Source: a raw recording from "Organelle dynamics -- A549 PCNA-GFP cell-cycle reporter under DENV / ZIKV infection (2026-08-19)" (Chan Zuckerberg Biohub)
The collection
Live A549 human lung adenocarcinoma cells, endogenously tagged with PCNA-GFP and seeded at 70,000 per well, were left uninfected (well B2) or infected at MOI 5 with Dengue virus (B3) or Zika virus (B4), 25 fields each. They were imaged in 3D on the mantis correlative label-free and light-sheet microscope.

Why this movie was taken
It is one field of the uninfected control, well B2, and was not chosen for what it shows. Left panel: PCNA-GFP fluorescence (white), a reporter of S-phase DNA replication foci. Right panel: label-free phase of the same field, one plane. No channel reports infection. 67 frames, 30 min apart, cover 5 to 38 h after the other wells were infected; 0.227 µm per pixel. No clock or scale bar is printed in the frames shown. The fluorescence is a projection that may not span the cells' whole depth, reduced in size and shown at gamma 0.55 with fixed contrast; the brightest parts can saturate. Bleaching, drift and focus are uncorrected. Fields of one well can overlap, so they are not independent replicates.

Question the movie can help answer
How do PCNA-GFP signal, cell-cycle state and cell appearance behave over time without added virus, as a baseline for the infected wells?

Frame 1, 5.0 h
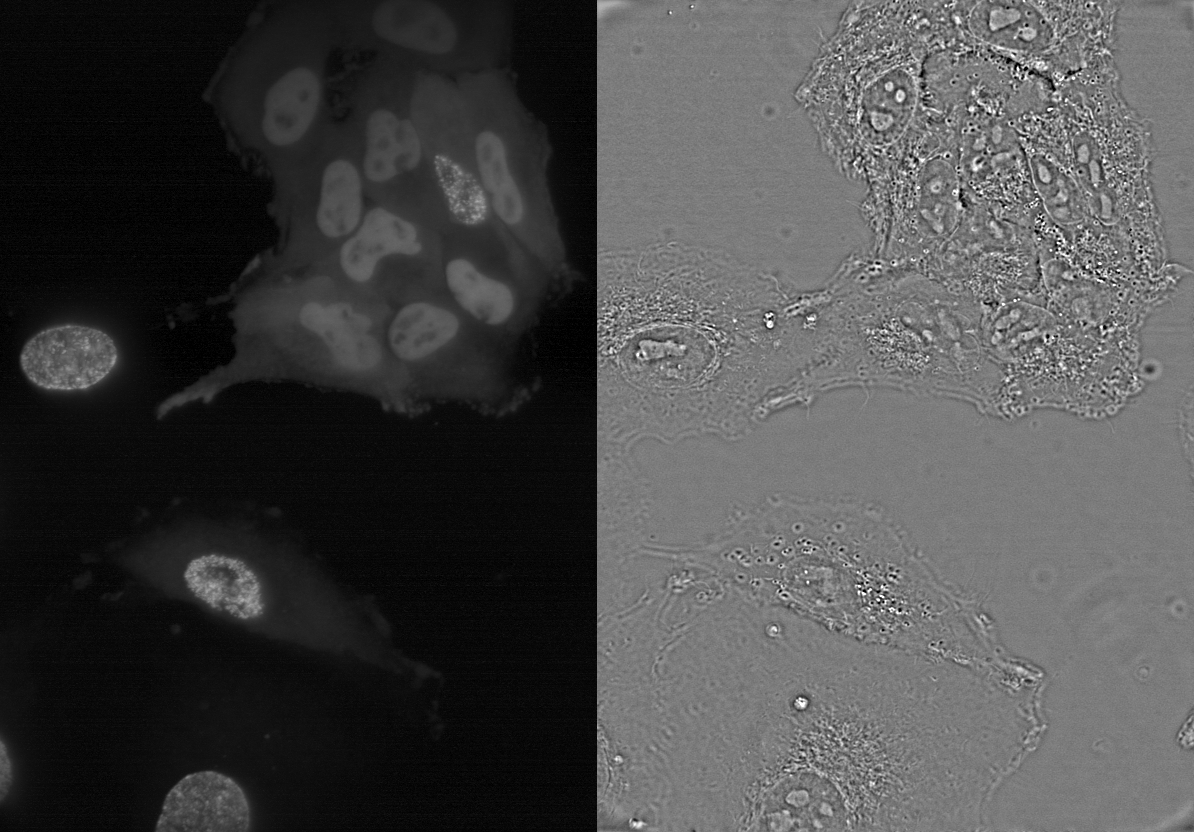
These A549 cells are cycling without added virus, and PCNA-GFP reports where each one stands. PCNA is the sliding clamp that holds DNA polymerases on their template. It is known to load at clustered replication forks as foci in S phase, and to spread through the nucleoplasm in G1 and G2, so a diffuse nucleus alone does not separate those two phases. The phase image adds nucleoli, cell borders and cytoplasmic granules. The baseline to establish is how cells pass through replication and division, and how their appearance drifts, before similar changes in the Dengue or Zika wells are blamed on infection.

At 5 h the field holds cells at different stages, though most of the packed epithelial island looks alike. Most island cells hold PCNA diffusely, with dark gaps that match the nucleoli seen in phase, so they are outside S phase. One island cell is replicating, its nucleus filled with foci, as is the elongated cell below, whose foci surround a dark, probably nucleolar, area. The very flat cells at left and bottom carry finer, dense puncta, so they are replicating too, but one frame cannot say how far through S phase they are. Their cytoplasm shows almost no PCNA, perhaps because it is so thin. No cell is rounded for mitosis, and none looks to be dying.

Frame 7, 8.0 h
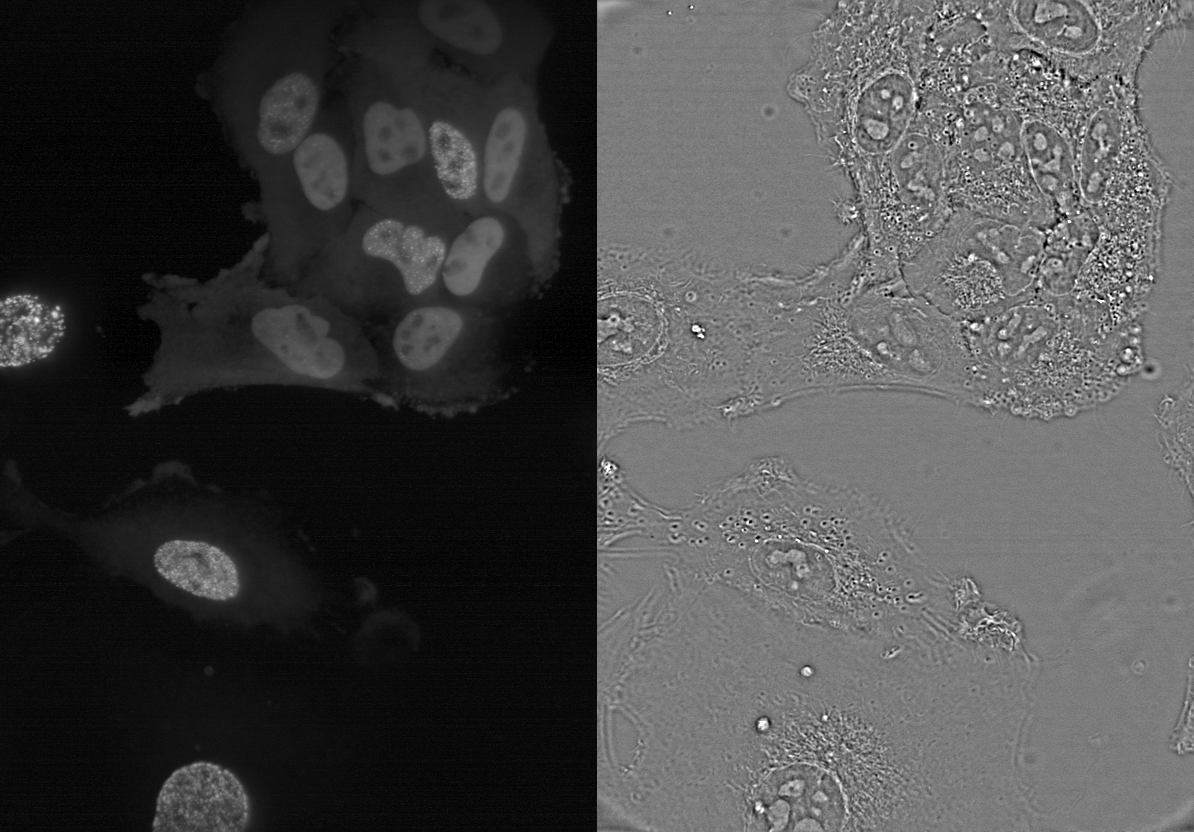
Two island cells have started replicating, so their diffuse PCNA at 5 h was G1, not G2. The lobed central nucleus is still smooth at 7.5 h and filled with puncta at 8 h, and the upper-left nucleus has also become punctate. Origins are probably firing at many sites, loading PCNA from the nucleoplasmic pool onto new forks.

The flat cell at left is moving through S phase: its fine, dense puncta sharpen by 6.5 h and become fewer, larger, brighter clusters by 8 h, probably as forks shift toward late-replicating heterochromatin. Its fine puncta at 5 h lay only a few hours before this late-looking pattern, which fits mid S better than early S. The flat cell at the bottom changes less. The first replicating island cell and the elongated cell keep their foci for the full 3 h, though the elongated cell's become finer and more even, either as it leaves an earlier clustered stage or partly through focus.

The elongated cell ruffles and draws in its tail, while the island's edge cell broadens its lamella. No cell divided or died.

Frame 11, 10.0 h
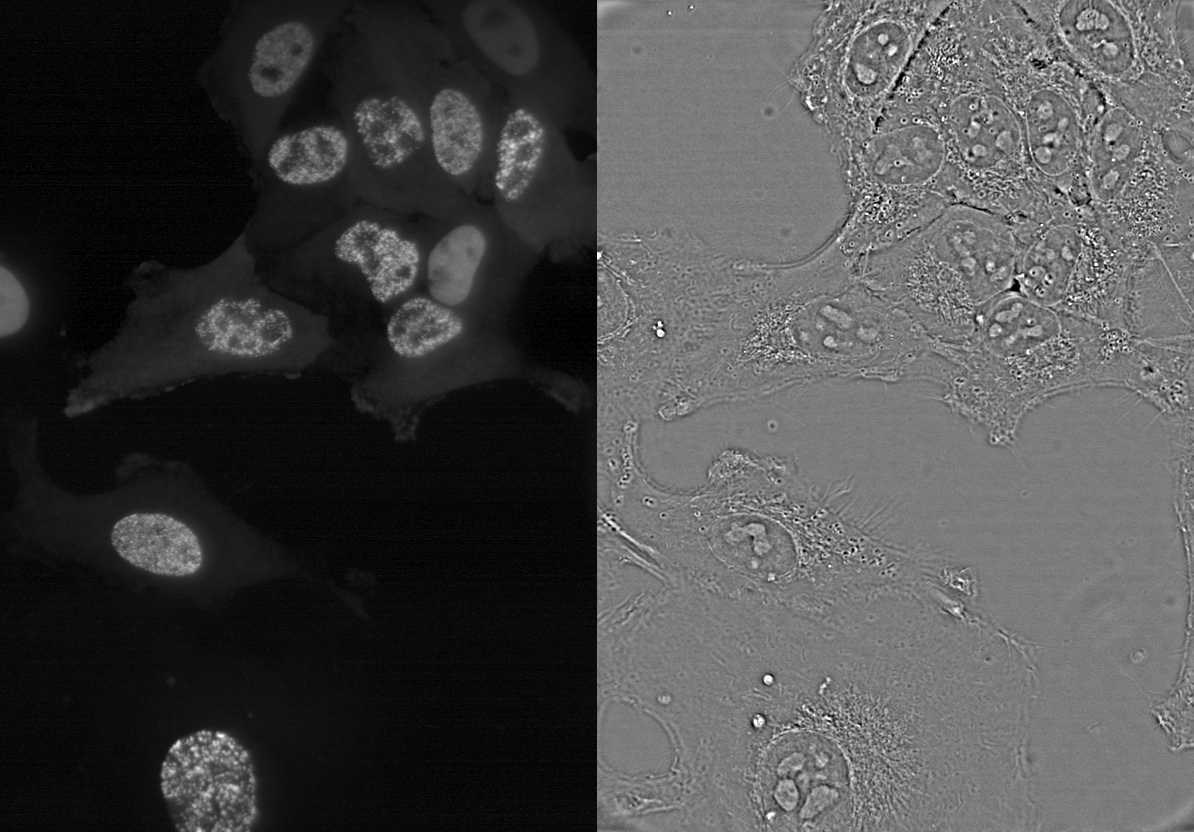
Most of the island is starting S phase almost together. Five more nuclei go from smooth PCNA to foci: two by 8.5 h along with the edge cell's first few puncta, then one around 9 to 9.5 h and the rightmost by 10 h. Only two visible island nuclei remain diffuse, so the island is far better aligned than the flat cells around it. Recent plating or shared ancestry may have aligned these cells, but the movie cannot tell.

The left flat cell finishes replication: its coarse clusters thin to isolated, mostly peripheral foci at 9 h and are gone at 9.5 h. Clamps have probably unloaded after late heterochromatin was copied, placing it in G2. The bottom flat cell now forms coarser clusters, about 2 h behind.

The earliest island replicator also shifts from clustered to fine, even foci, as the elongated cell did. This looks like normal progression, so fine, dense puncta probably mark mid rather than early S. The island's lower and right margins spread. No cell divided or died.

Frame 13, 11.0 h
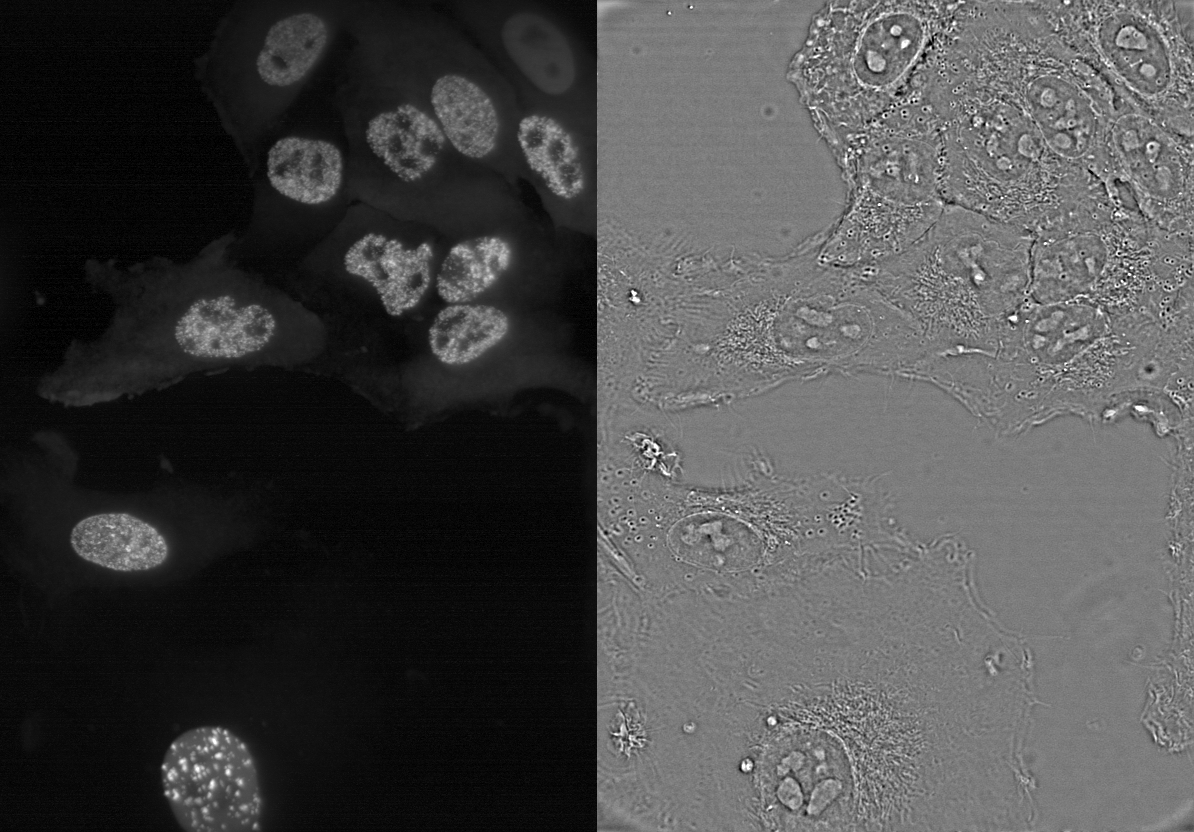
Another island cell enters S phase. The nucleus beside the lobed one holds smooth PCNA at 10 h, then bright, clustered foci at 10.5 h, so it was in G1 and loaded clamps within one 30 min interval. The foci start concentrated toward one end, where origins probably fire first, and are more widespread by 11 h. Only the dim top-right nucleus stays diffuse; it could be G1 or G2. The upper-left replicator now has finer, more even foci, which again supports clustered foci first and fine ones later.

The bottom flat cell moves deeper into late S: its clusters resolve into fewer, bright, well-separated spots, probably the last heterochromatin domains. The elongated cell gains some brighter spots among its fine puncta, perhaps the start of the same shift.

The elongated cell also draws in its trailing end and shifts its nucleus the other way, a sign of migration. The left flat cell's nucleus leaves the field while the bottom nucleus stays put, so the cell probably moved and its G2 cannot be followed. No visible cell divided or died.

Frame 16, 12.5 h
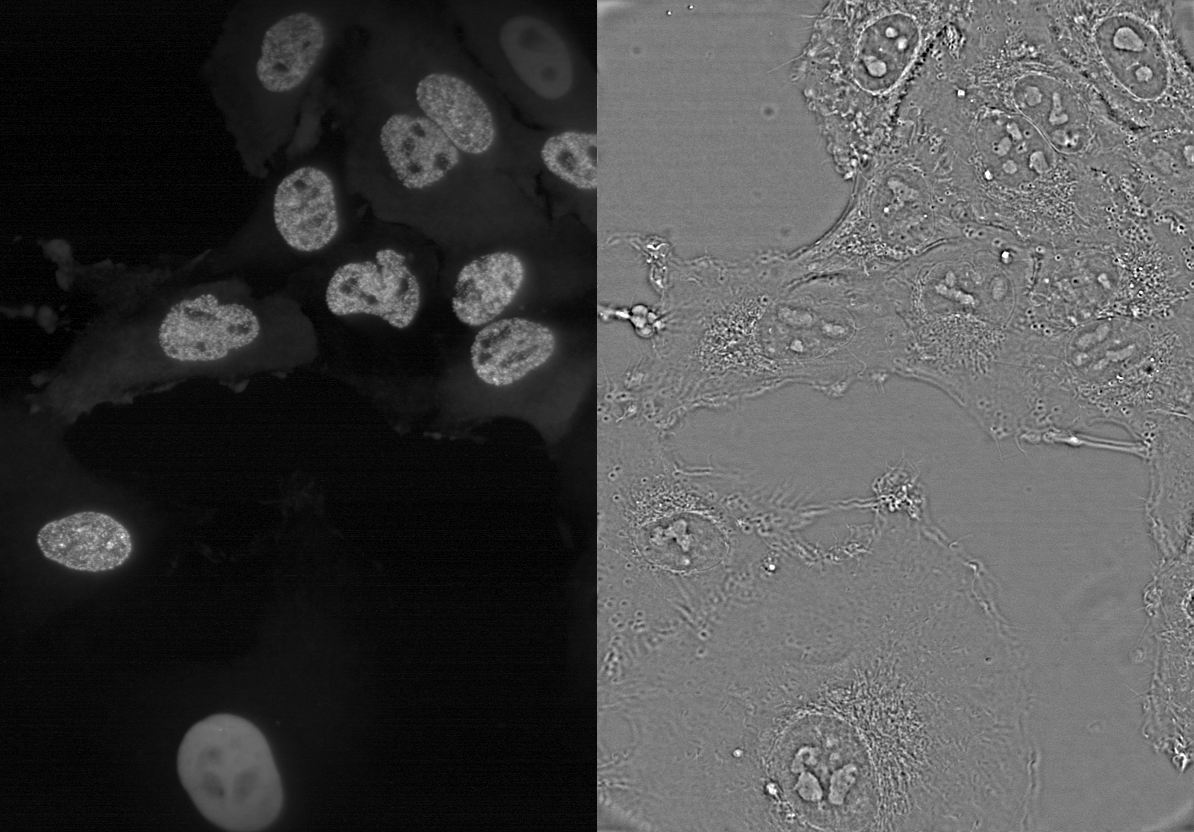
The bottom flat cell finishes replicating and enters G2. PCNA fills its nucleus with bright, well-separated spots at 11 h, but is nearly smooth by 11.5 h and stays so, excluded only from the nucleoli, while the nucleoplasm brightens. The last clamps were probably unloaded into the soluble pool within about 30 min; in other work the ATAD5 complex does this. It is the second cell to end S phase this way, about 2 h after the left flat cell, and it gives a followable G2 with a known start.

The island continues through S phase. The latest starter, beside the lobed nucleus, goes from bright, uneven clusters to finer, more evenly spread foci about 2 h after its onset, and the lobed nucleus, edge cell and others also become finer. This strengthens clustered-then-fine as normal early progression. The dim top-right nucleus remains diffuse.

The elongated cell keeps migrating, its nucleus shifting away from a thin process that ends in a ruffled tip. No cell divided or died.

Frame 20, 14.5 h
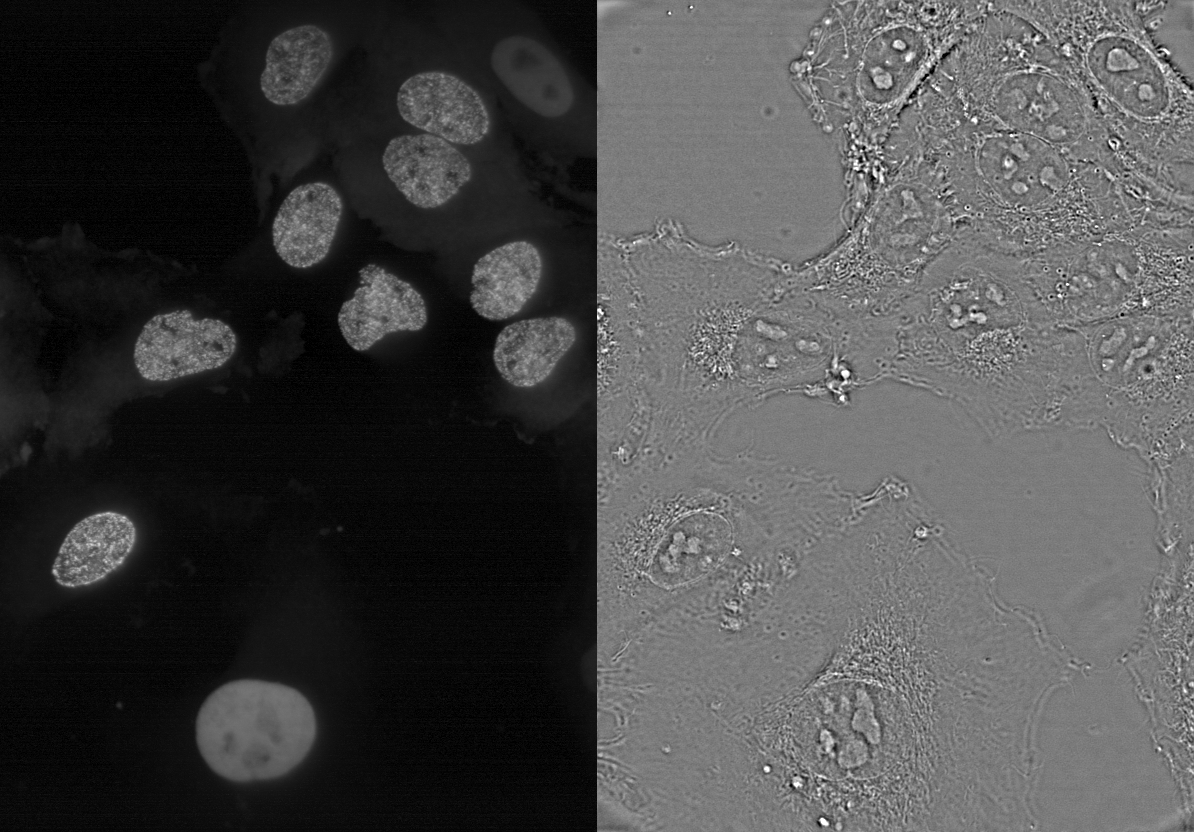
The replicating cells progress through S phase, and the elongated cell now approaches its late stage. Its PCNA foci, scattered through the nucleus at 12.5 h, increasingly line the nuclear edge and form bright internal patches by 14.5 h. Forks have probably reached peripheral and perinucleolar heterochromatin, which in other mammalian cells replicates in mid to late S. Its S phase has lasted at least 9.5 h.

The island cells stay in S with dense foci. In the lobed nucleus and several neighbours, the PCNA-free nucleolar gaps shrink, although phase still shows nucleoli. Foci may be loading around nucleoli, but nuclear shape or focus in the projection could also fill these gaps.

The bottom flat cell remains diffuse, now about 3 h into G2, as its nucleus shifts inward and becomes rounder in outline without mitotic rounding. Its lamella advances toward the right-hand neighbour. The island's edge cell shifts away from the lobed one. The dim top-right nucleus still shows no foci, and no visible cell divided or died.

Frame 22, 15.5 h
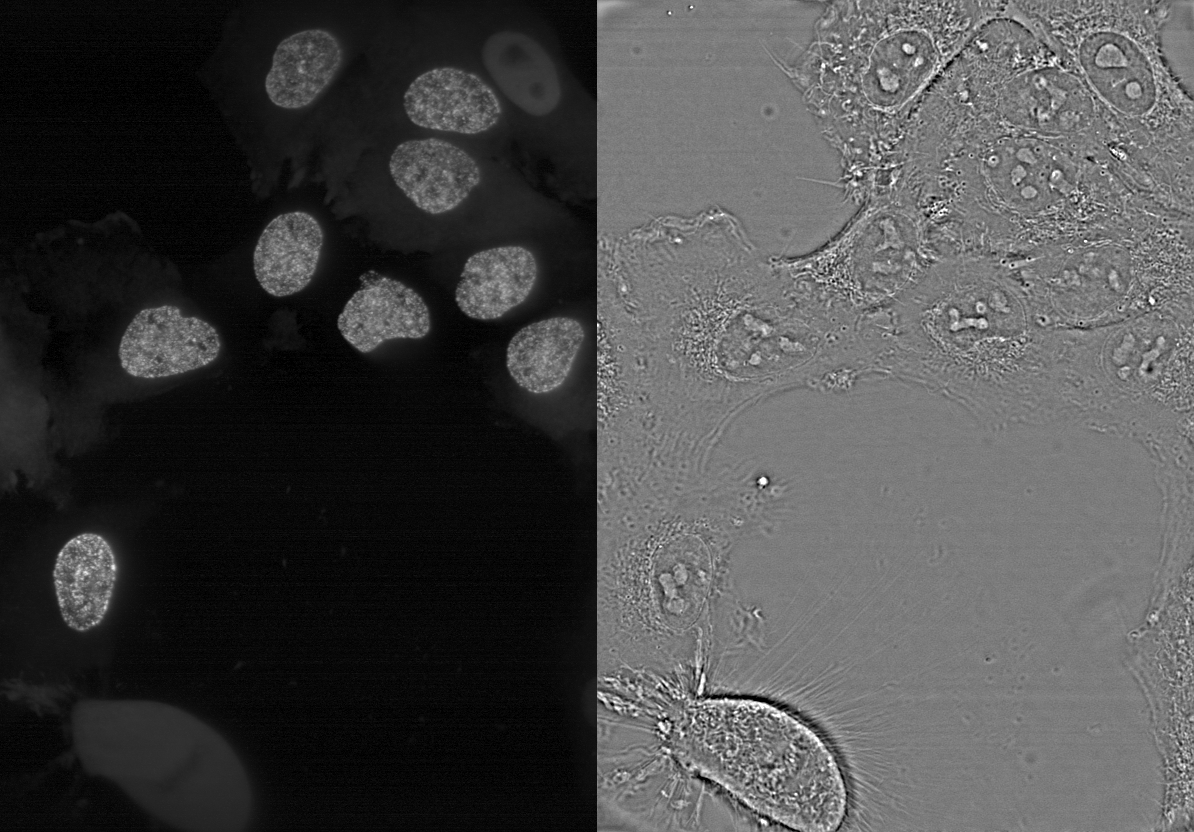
The bottom flat cell enters mitosis, the first seen in this field. At 15 h its nucleoli have faded in phase and its PCNA turns mottled with blurred gaps, as expected in prophase when nucleoli disassemble and condensing chromosomes exclude the clamp. By 15.5 h the nuclear boundary is gone and PCNA spreads dimly through the cell body, as expected once nuclear envelope breakdown releases the soluble pool. A narrow dark bar crosses this PCNA-filled body, consistent with chromosomes already gathered into a metaphase plate seen edge-on. The cell's smooth PCNA began by 11.5 h, so G2 lasted about 3.5 to 4 h.

Its broad lamella retracts within the same 30 min, leaving a thick, compact but still elongated body with fine retraction fibers over its former footprint. Focal adhesions are probably disassembling as cortical tension rises. The preceding S-to-G2 sequence, the plate-like bar, the smooth outline and the lack of blebbing argue against death.

The elongated cell goes deeper into late S, with brighter foci at its nuclear edge. The other island replicators stay in S, and the top-right nucleus remains diffuse.

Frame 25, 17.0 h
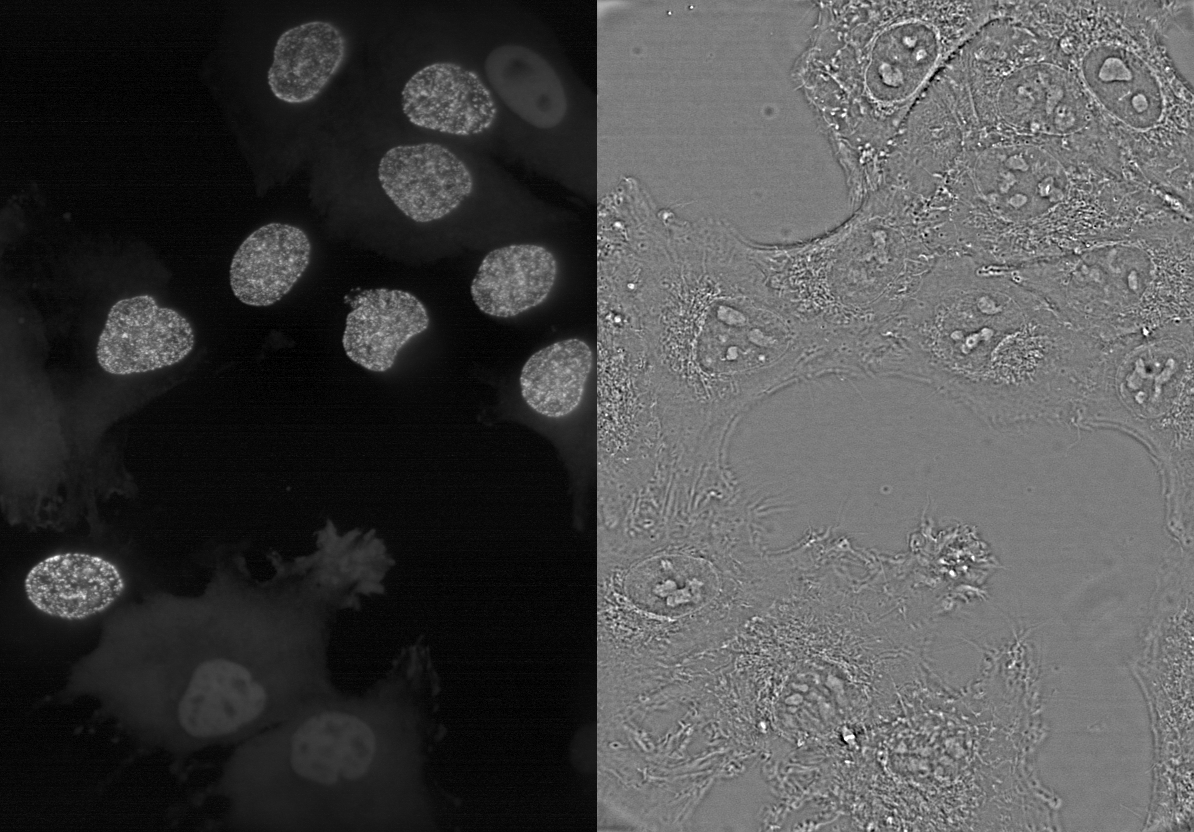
The bottom flat cell completes division, confirming the earlier mitosis reading and giving two daughters with a known birth time. At 16 h it is a two-lobed, heavily blebbing body, probably in late anaphase or cytokinesis. By 16.5 h two flattening cells each hold a dim, smooth nucleus, so the envelopes have re-formed within about 1 to 1.5 h of breakdown. By 17 h these nuclei are larger and stand out more from the cytoplasm, with PCNA-free gaps where nucleoli are probably rebuilding. Import is probably returning PCNA from the cytoplasm, which still holds much of it. The absence of foci fits early G1. Their ruffling margins quickly reoccupy the mother's footprint. Blebbing alone, then, is no sign of infection or death.

The elongated cell, still in S after at least 12 h, gathers brighter foci along its nuclear rim and in internal patches, probably around nucleoli, while its nucleus reorients. The lobed nucleus becomes more deeply indented around a granular, organelle-rich area. The other island replicators keep their foci, and the top-right nucleus stays diffuse.

